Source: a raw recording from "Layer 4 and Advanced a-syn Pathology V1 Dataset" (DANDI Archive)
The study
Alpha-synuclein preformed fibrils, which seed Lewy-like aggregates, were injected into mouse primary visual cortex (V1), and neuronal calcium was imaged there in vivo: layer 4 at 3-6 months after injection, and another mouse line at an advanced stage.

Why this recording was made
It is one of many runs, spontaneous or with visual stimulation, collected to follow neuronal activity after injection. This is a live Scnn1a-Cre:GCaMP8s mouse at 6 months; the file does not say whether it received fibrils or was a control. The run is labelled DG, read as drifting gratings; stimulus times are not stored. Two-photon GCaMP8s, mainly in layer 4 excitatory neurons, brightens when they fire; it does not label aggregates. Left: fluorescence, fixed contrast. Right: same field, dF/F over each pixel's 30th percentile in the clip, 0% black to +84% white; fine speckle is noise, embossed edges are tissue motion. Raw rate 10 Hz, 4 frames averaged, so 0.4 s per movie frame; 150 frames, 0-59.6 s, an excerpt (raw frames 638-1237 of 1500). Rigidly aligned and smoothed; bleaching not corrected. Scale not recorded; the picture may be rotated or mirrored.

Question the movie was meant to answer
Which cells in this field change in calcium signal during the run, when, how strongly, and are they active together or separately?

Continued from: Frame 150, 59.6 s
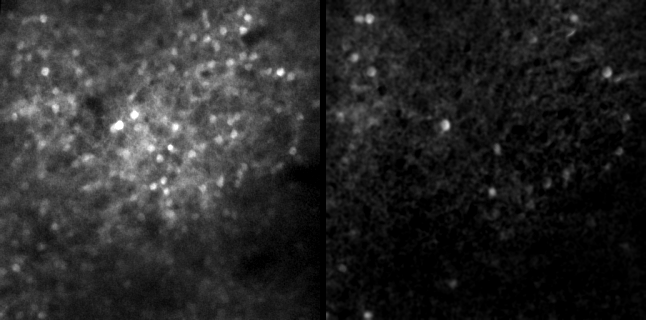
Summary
GCaMP8s reports calcium entering mainly layer 4 excitatory neurons as they fire; these cells normally pass thalamic visual input to the upper layers. Over 59.6 s, the network alternated between quiet periods and field-wide neuropil rises that probably reflect shared input. The strongest, about 19-28% above baseline, came at 2.8-4.8, 8.0-9.2, 22.8-26.4, 28.8-30.0, 38.0-39.2 and 46.4-47.2 s; motion or focus adds to parts of most of them. Smaller, briefer rises of about 11-16% at 13.2, 16.8, 21.2, 32.8, 48.8, 57.2 and 59.2 s came mostly in sharp frames.

On top of this, a few neurons at a time fired in separate bouts, from under a second to about 8 s. Examples are a central cell at 0-1.2 s, one beside the vessel-like gap at about 2-7 s, a central-cluster cell at 6.8-10.4 and again at 13.6-16.8 s, corner cells at 12-14 s, two distant edge cells at 29.6-34 s and another corner cell at 38.8-41.6 and 46.4-54.8 s. Many bouts outlasted the shared signal. Shared activity was weakest in the last 10 s; its troughs did not sink steadily, so bleaching does not explain this.

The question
Partly answered. The movie shows which cells change and when: the central neuron at 0.0 s, a far-corner cell at 13.2 s, two edge cells at 30.0 s, and two corner cells plus an elongated flank neuron at 47.2 s. The strongest reach or exceed +84% dF/F, so their peaks are clipped; others rise modestly.

Activity is mixed. The 40 most active somata partly follow the neuropil (median correlation about 0.67, which includes neuropil light inside the soma), but their strong bouts are separately timed, best shown at 6.0, 10.4, 31.2 and 41.6 s, when cells stay bright over quiet neuropil. Motion and focus shifts blur event onsets, notably at 8.0, 24.4 and 46.0 s. Single grating responses and fibril effects cannot be judged.

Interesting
1. Some distant neurons are repeatedly co-active. A corner cell and one at the opposite edge rise together at 11-13, 23-24 and 29.6-36 s (correlation 0.74; no more than 0.24 when one trace is shifted in time), though the edge cell is also active without it at 56-59 s. Two corner cells pair more loosely at 39-42 and 46-48 s. Shared tuning or a recurring ensemble could explain this. Confidence is moderate for co-activity, low for its cause. Test by correlating motion-corrected traces across the full run, and by mapping tuning.

2. Part of the shared signal may be paced by the gratings. Neuropil rises recur mostly 3-5 s apart, with a weak rhythm near 4.2 s, clearest in the first half. The other four grating runs of this dataset that were compared show a rhythm near 3.9-4.0 s, and a spontaneous run from this mouse, at 3 months, shows none. In layer 2/3 of mouse V1, neuropil responds to drifting gratings more reliably than somata [PMC5519560]. Confidence is low to moderate for this run. Movement is a poor general explanation: one strong smear, at 46.0 s, comes just before a jump, but most rises follow no blurred frame. Test with stimulus times, pupil and running records, plus a calcium-insensitive reference fluorophore.

3. Some bouts long outlast shared events, especially the corner neuron's from 46.4 s. Prolonged calcium elevation is well supported; sustained firing is probable. Selective drive, altered excitability or slow calcium clearance could explain it; in cortex of another synuclein-seeded mouse, transients grew larger without a change in decay [PMC8643497]. Test with targeted electrical recording, stimulus times, and fibril-injected versus control mice with aggregate histology.

